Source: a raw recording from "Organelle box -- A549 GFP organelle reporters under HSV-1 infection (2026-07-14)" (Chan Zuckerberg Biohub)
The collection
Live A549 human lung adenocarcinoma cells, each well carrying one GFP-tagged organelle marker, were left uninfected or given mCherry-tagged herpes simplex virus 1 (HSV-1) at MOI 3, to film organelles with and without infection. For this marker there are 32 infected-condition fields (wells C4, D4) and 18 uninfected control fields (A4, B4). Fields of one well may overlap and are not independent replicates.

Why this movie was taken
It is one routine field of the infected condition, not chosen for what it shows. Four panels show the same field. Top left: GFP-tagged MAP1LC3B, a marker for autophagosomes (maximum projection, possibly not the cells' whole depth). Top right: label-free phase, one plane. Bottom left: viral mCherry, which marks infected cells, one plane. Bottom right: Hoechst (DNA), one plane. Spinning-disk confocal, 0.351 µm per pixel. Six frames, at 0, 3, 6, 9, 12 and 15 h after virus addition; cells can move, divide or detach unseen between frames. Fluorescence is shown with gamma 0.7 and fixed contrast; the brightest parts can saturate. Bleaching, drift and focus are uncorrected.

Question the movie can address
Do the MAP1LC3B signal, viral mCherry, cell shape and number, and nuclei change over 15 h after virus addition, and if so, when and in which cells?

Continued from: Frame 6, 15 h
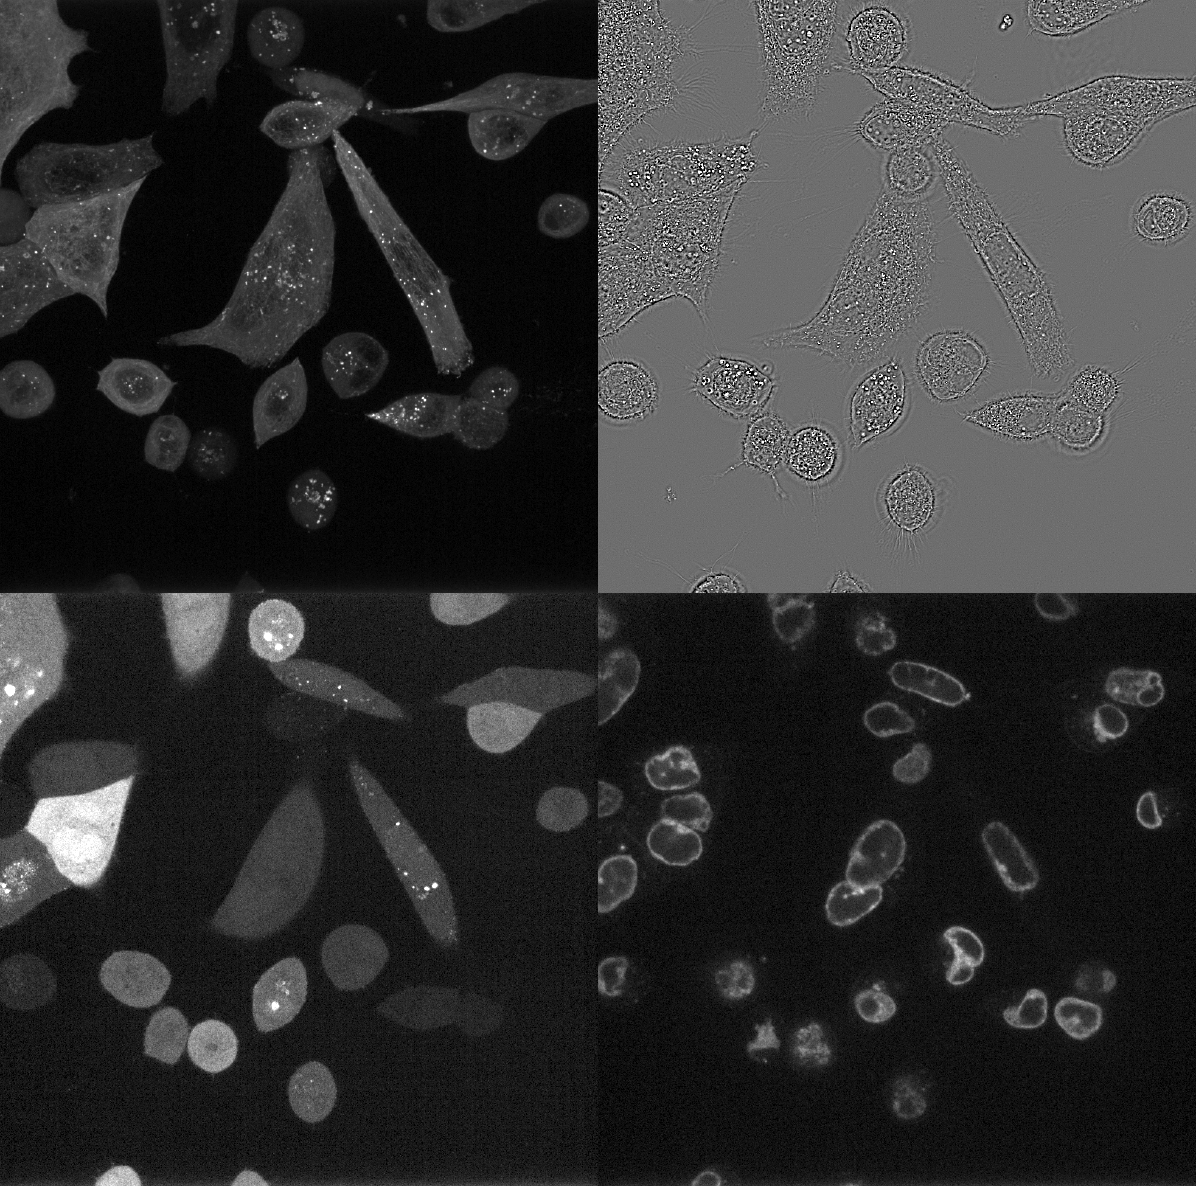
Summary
HSV-1 enters A549 cells, expresses its genes in the nucleus and remodels the host cell, while autophagy continually makes and clears LC3B-marked membranes. At 0 h most cells are spread, with evenly stained nuclei, diffuse or fibrous LC3B and uneven puncta. By 3 h cells at the group's lower edge round up, one with a trace of mCherry. At 6 h mCherry becomes detectable in a subset, including that rounded trio, and the first nuclei show Hoechst pushed to the rim, probably by viral replication compartments. By 9 h expression spreads, contraction opens the group and many cells have more LC3B puncta. From 12 to 15 h mCherry rises and reaches most cells, rimmed nuclei become common and puncta thin in some cells, while the lowest cell gathers coarse clumps. Rounding partly reverses in several cells. Infection is therefore asynchronous, as in other HSV-1 work, where onset varied by more than 3 h between cells [PMC5671993]. Bright LC3B puncta peak field-wide at 9 h, but individual cells follow different courses.

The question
The movie answers this partly. Viral mCherry clearly rises, from a subset at 6 h to most cells by 15 h. Shape changes clearly too: edge cells round by 3 h, and the area covered by cells falls about 40% by 9 h and 45% by 15 h. In four uninfected fields it grows by 44–60% over 15 h as cells stay spread and divide, with no mCherry; a field of a second infected well also contracts by 3 h. Early contraction therefore goes with the infected wells, though its cause in any one cell is unproven. Nuclear remodelling starts at 6 h and is clear at 9–15 h, in cells with strong and weak mCherry; uninfected nuclei show no such progressive trend. Bright LC3B puncta nearly double from 6 to 9 h, then fall by about half by 15 h. Uninfected fields lack this peak, but so does the second infected field, so it is not a consistent infection response; contraction and focus complicate it, and flux is not measured. Cell number stays near 30 nuclei here while uninfected fields gain roughly a quarter to two-fifths, which suggests halted division rather than cell loss, although three-hour gaps hide movement and division.

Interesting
1. Nuclear remodelling does not scale with mCherry. The central and rod-like cells have strongly rimmed nuclei at 12 h despite weak mCherry, and a spindle-shaped cell above them has one with no clear mCherry until 15 h, whereas the polygonal cell is far brighter. Genome replication and reporter accumulation may be uncoupled, or the reporter may simply lag. Confidence is moderate; label ICP8 or viral DNA, and block viral polymerase.

2. The central cell and its lower neighbour, separate at 9 h, share one outline and even mCherry around two nuclei at 12–15 h. The polygonal cell likewise encloses two nuclei from 9 h, which rim at different times. This suggests glycoprotein-driven fusion. Confidence is moderate, as overlap remains possible; test with membrane dye, z-stacks, faster imaging and a gB-deficient virus.

3. mCherry takes different forms: it stays diffuse with nuclear enrichment in the polygonal cell, but forms puncta that coarsen in the rod-like cell by 15 h. The puncta could be viral assemblies or lysosomal deposits. The difference is clear, its meaning uncertain; test with capsid, Golgi and LAMP1 labels, and compare LC3B overlap with and without bafilomycin.

